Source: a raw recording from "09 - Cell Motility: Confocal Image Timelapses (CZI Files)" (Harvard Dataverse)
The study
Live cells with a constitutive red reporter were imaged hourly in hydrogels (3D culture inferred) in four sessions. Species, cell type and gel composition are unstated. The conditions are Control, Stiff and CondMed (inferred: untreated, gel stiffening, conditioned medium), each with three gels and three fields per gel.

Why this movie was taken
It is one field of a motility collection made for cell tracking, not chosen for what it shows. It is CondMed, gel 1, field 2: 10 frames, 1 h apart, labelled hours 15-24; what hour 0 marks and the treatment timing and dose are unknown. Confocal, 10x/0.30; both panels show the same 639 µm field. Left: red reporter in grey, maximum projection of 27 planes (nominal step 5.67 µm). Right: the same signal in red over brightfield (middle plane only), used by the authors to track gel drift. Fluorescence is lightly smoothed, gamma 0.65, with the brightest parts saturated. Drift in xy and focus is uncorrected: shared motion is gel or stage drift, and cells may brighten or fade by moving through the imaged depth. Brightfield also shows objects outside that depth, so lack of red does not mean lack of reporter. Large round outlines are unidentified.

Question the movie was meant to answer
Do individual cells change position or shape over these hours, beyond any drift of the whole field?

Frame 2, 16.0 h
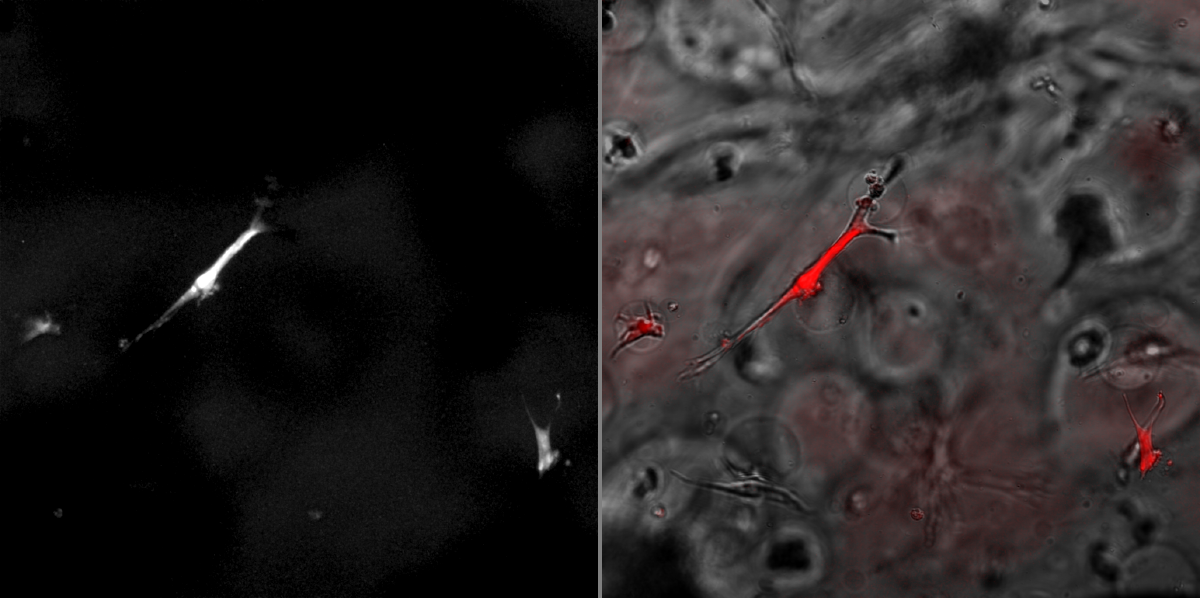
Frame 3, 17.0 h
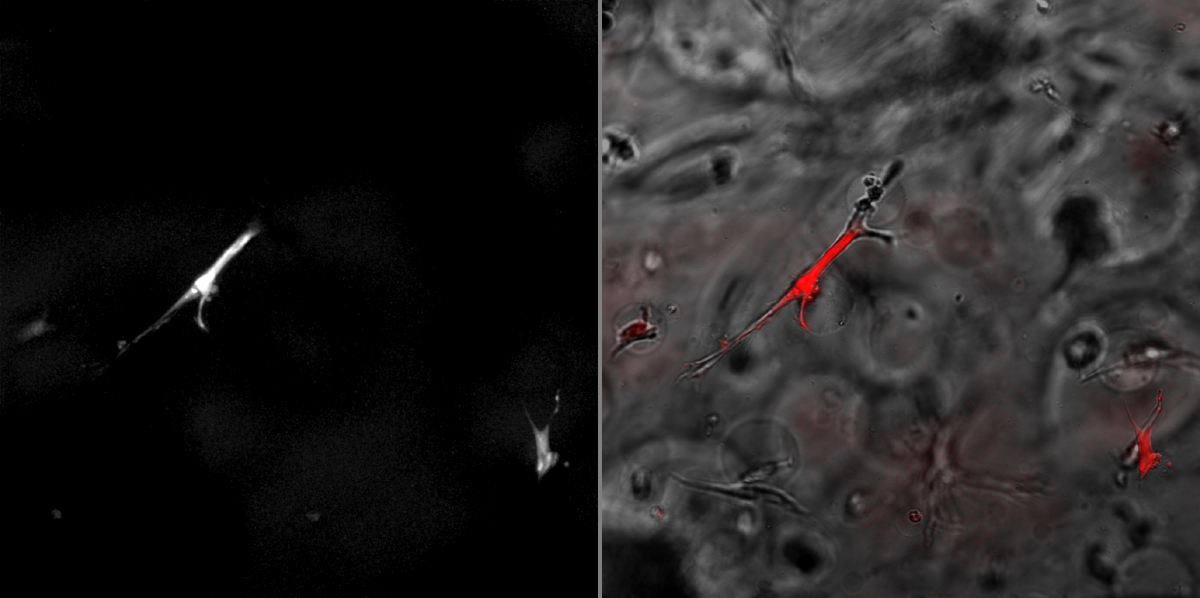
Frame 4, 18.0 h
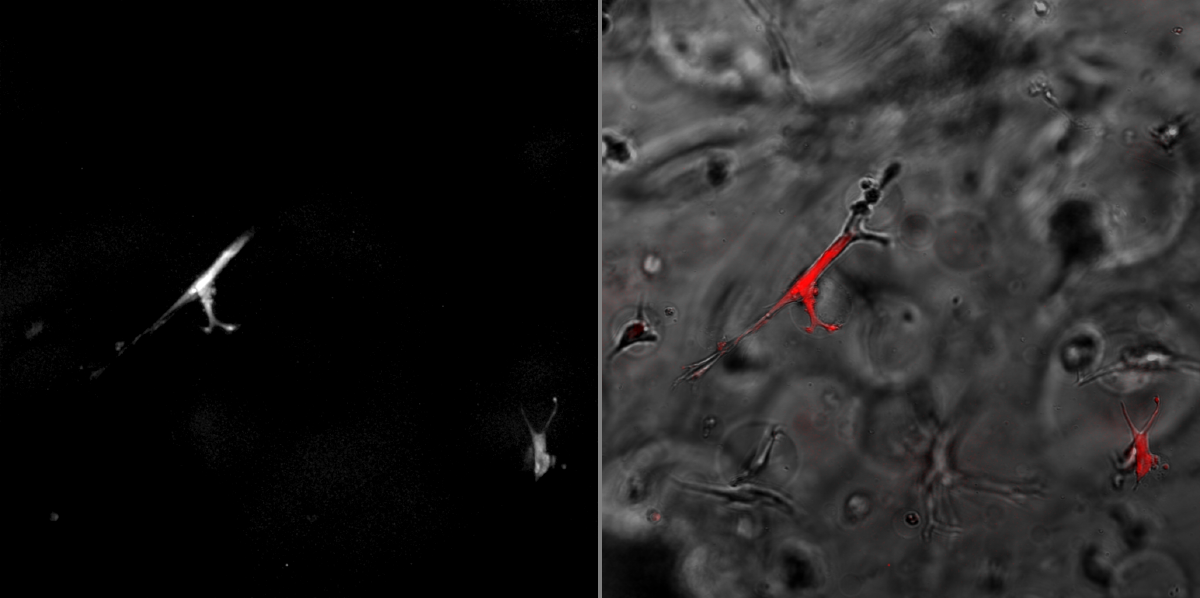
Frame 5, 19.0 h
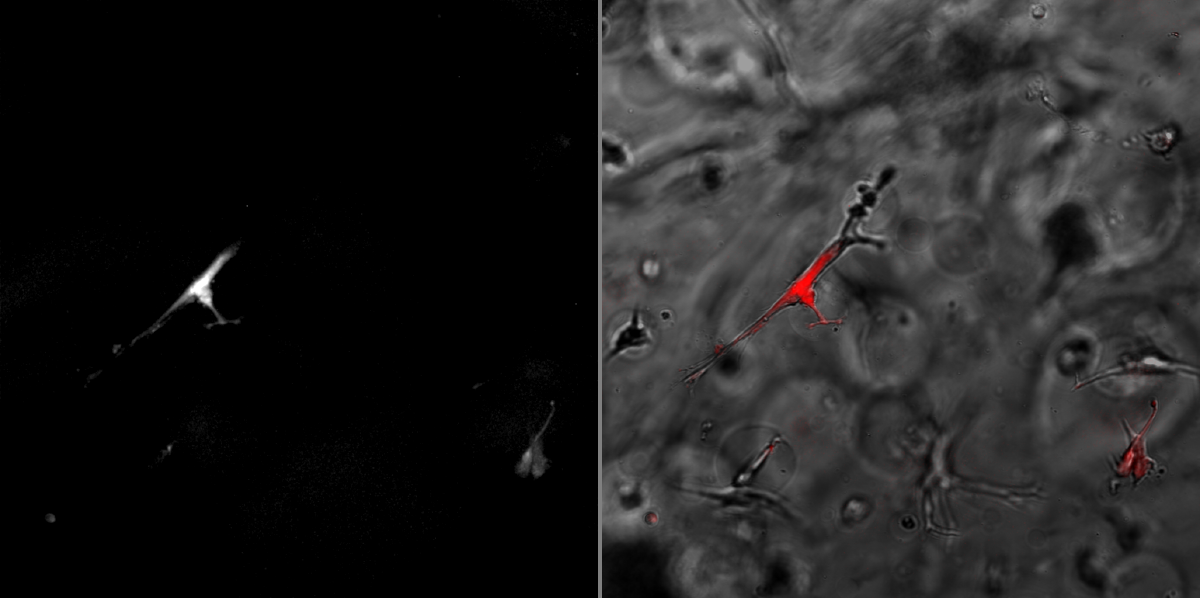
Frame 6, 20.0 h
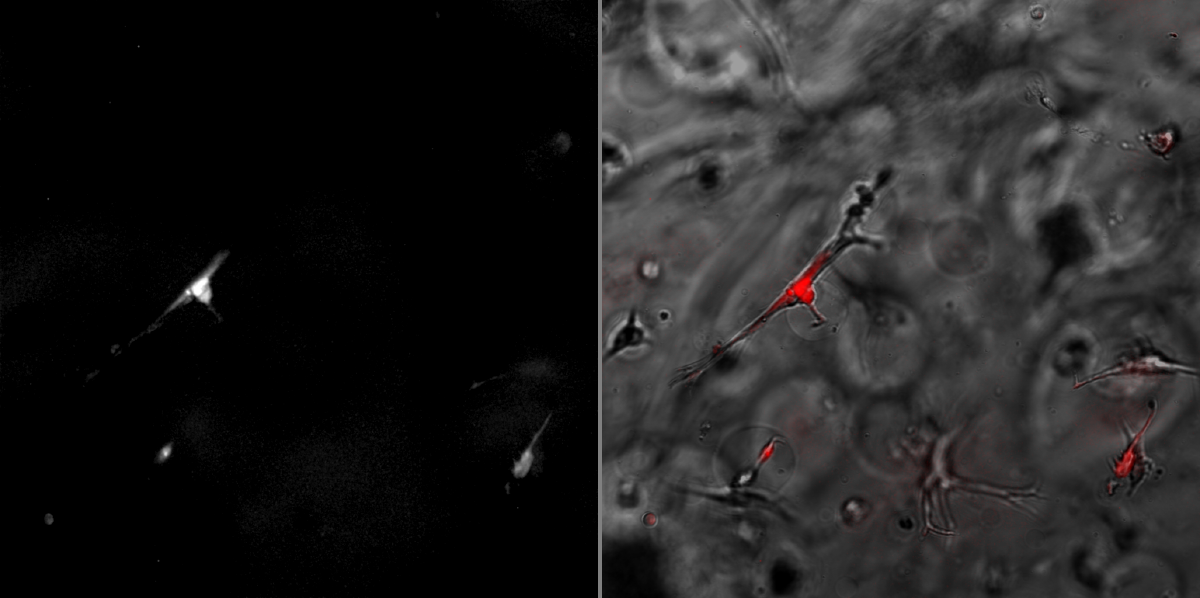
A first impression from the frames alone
Central cell loses reporter toward its mid-body while unlabelled parts still look sharp in brightfield. Seen: reporter disappears from the fork and beads by 17 h, then from the upper body at 19-20 h. By 21-22 h it remains mainly at the thick base of the side arm, with little left in the tail. The fork and beads still look crisp in brightfield at 17-19 h, after losing reporter. The background gives 27 planes at nominal 5.67 µm steps, with brightfield taken from the middle plane. A part that had left the stack should then be about 70 µm from the brightfield plane and badly blurred. Inference: simple depth shift, the notes' main explanation, fits poorly at 17-19 h. Alternatives are cytoplasm withdrawing from the end, loss of cytosolic reporter, a thickness and detection-threshold effect, or a brightfield plane that is not really mid-stack. The blur at 22-24 h still supports some focus change.

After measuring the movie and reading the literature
Red cell probably fades through focus drift
A cell that seems to lose its red label from one end is most likely drifting out of the imaged layer: in the two fields of its gel 10 of 22 red objects faded and 11 lit up, while in four fields of other gels 52 of 63 kept their red.

The finding concerns one cell in one movie. The decisive test, the depth of red in each part of the cell, needs the raw z stack and could not be run. The pattern itself is real: red goes first from the forked, beaded end, then the upper body, and last from the thick mid-body, while the fork is still crisp in brightfield at 17-19 h. The tail and side arm fade too.

The first reader argued that a depth shift fits poorly, because a part outside the stack should be about 70 um from the brightfield plane. The other cells speak against that premise. In the two fields of this gel, 22 red objects could be tracked: 10 lost red, 11 gained it and 1 kept it. In four fields from three other gels, 52 of 63 kept it, 4 lost it and 7 gained it. Brightfield images of gel 1 also change far more over 9 h (correlation 0.27 in both fields, against 0.62-0.92 elsewhere). In 10 of the 11 objects gaining red, the brightfield core darkened, as expected when a transparent object passes through focus (PMC3928359). One cell, the left of a pair at lower right, gained and then lost red while recognisable in brightfield throughout. Red can therefore come and go close to brightfield focus. Why the effective layer differs from the nominal stack is unknown.

Several measurements did not help this reading. Objects losing red show no consistent brightfield change: 5 of 10 darkened and 5 brightened. Along the central cell, red loss did not follow darkening (rho 0.09) and only weakly followed peak sharpness (rho 0.42, p 0.09). A contrast minimum does move from upper mid-body to tail between 16 and 18-19 h, with red loss about 1-4 h later, but this was noticed afterwards, and no minimum is seen at the fork. Objects also change in still gels (11 of 63), so some single losses may be cell movement or cell-level change.

All six movies dip in haze and signal at 18-20 h, so some dimming is a session effect. General bleaching is unlikely: in other gels the signal at 24 h is 0.97-1.26 times that at 15 h.

A maximum projection of a limited stack, beside a single brightfield plane with gamma and saturation, could by itself produce this picture from a drifting gel. Cytoplasm withdrawing from the fork is not excluded for the first two hours, but nothing requires it, and it would leave the 21 of 22 changing objects unexplained. Only one of four gels shows the effect, so drift and that gel's other properties cannot be separated; a second gel with the same conditioned medium label mostly kept its red. The finding is best filed as a probable drift artefact, with the caution that sharp brightfield does not prove that a cell lies inside the fluorescence stack.

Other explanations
1. Cytoplasm withdraws from the fork, leaving a reporter-free sheath: about 5%. For: ordered loss with the fork crisp at 17-19 h; no lost-side brightfield test excludes it. Against: body not visibly thinned (by eye, width not measured), tail and arm fade, mid-body then vanishes, and 21 of 22 objects in this gel's two fields change as well. 2. Leak or death with loss of soluble reporter: about 3%. Against: a leak should empty connected cytoplasm together (established reasoning, not tested here); does not explain 11 gains. 3. General bleaching or reporter shut-off: about 1%. Against: in the 4 other-gel movies total signal at 24 h is 0.97-1.26 times that at 15 h. 4. Shared dip at 18-20 h: real, a contributor; in other gels it reverses. 5. Thickness and threshold: a likely contributor to the order of loss, and it could make the mid-body last without tilt. 6. Real cell movement within a still gel: possible for some single objects (4 lost and 7 gained of 63 in other gels), not for 21 of 22 with brightfield correlation 0.27.

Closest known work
Nearest: PMC3928359 (opened, passages): brightfield phase objects are nearly invisible at exact focus and change contrast sign through focus. Same: the optical principle used here. Differs: 100x/1.3, nanoparticles and bacteria, no reporter loss. PMC5943362 (opened, passages): compensates 40 um of focal drift in a 24 h brightfield time-lapse. Same: drift at this time scale. Differs: yeast, microfluidics. PMC11355451 (opened, passages): xy drift in multi-sample time-lapse, focus drift avoided by refocusing. Differs: not 3D gels. PMC9980292 (opened, passages): lung fibroblasts in a 3D hydrogel; no matching result and no link to this dataset found. One search for reporter loss with a persisting outline returned nothing matching. Left as new: nothing biological; only a caution for this dataset.

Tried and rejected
Red half-loss against brightfield darkening along the axis: no relation (rho 0.09, p 0.73); against peak-sharpness time: weak (rho 0.42, p 0.09). 'Objects losing red turn dark-cored': not upheld, 5 of 10 darken, so dropped. Haze as a focus clock: rejected, it dips in all 6 movies. General bleaching: rejected. A check returned no output; rerun as checks. Depth in um could not be measured from projections.

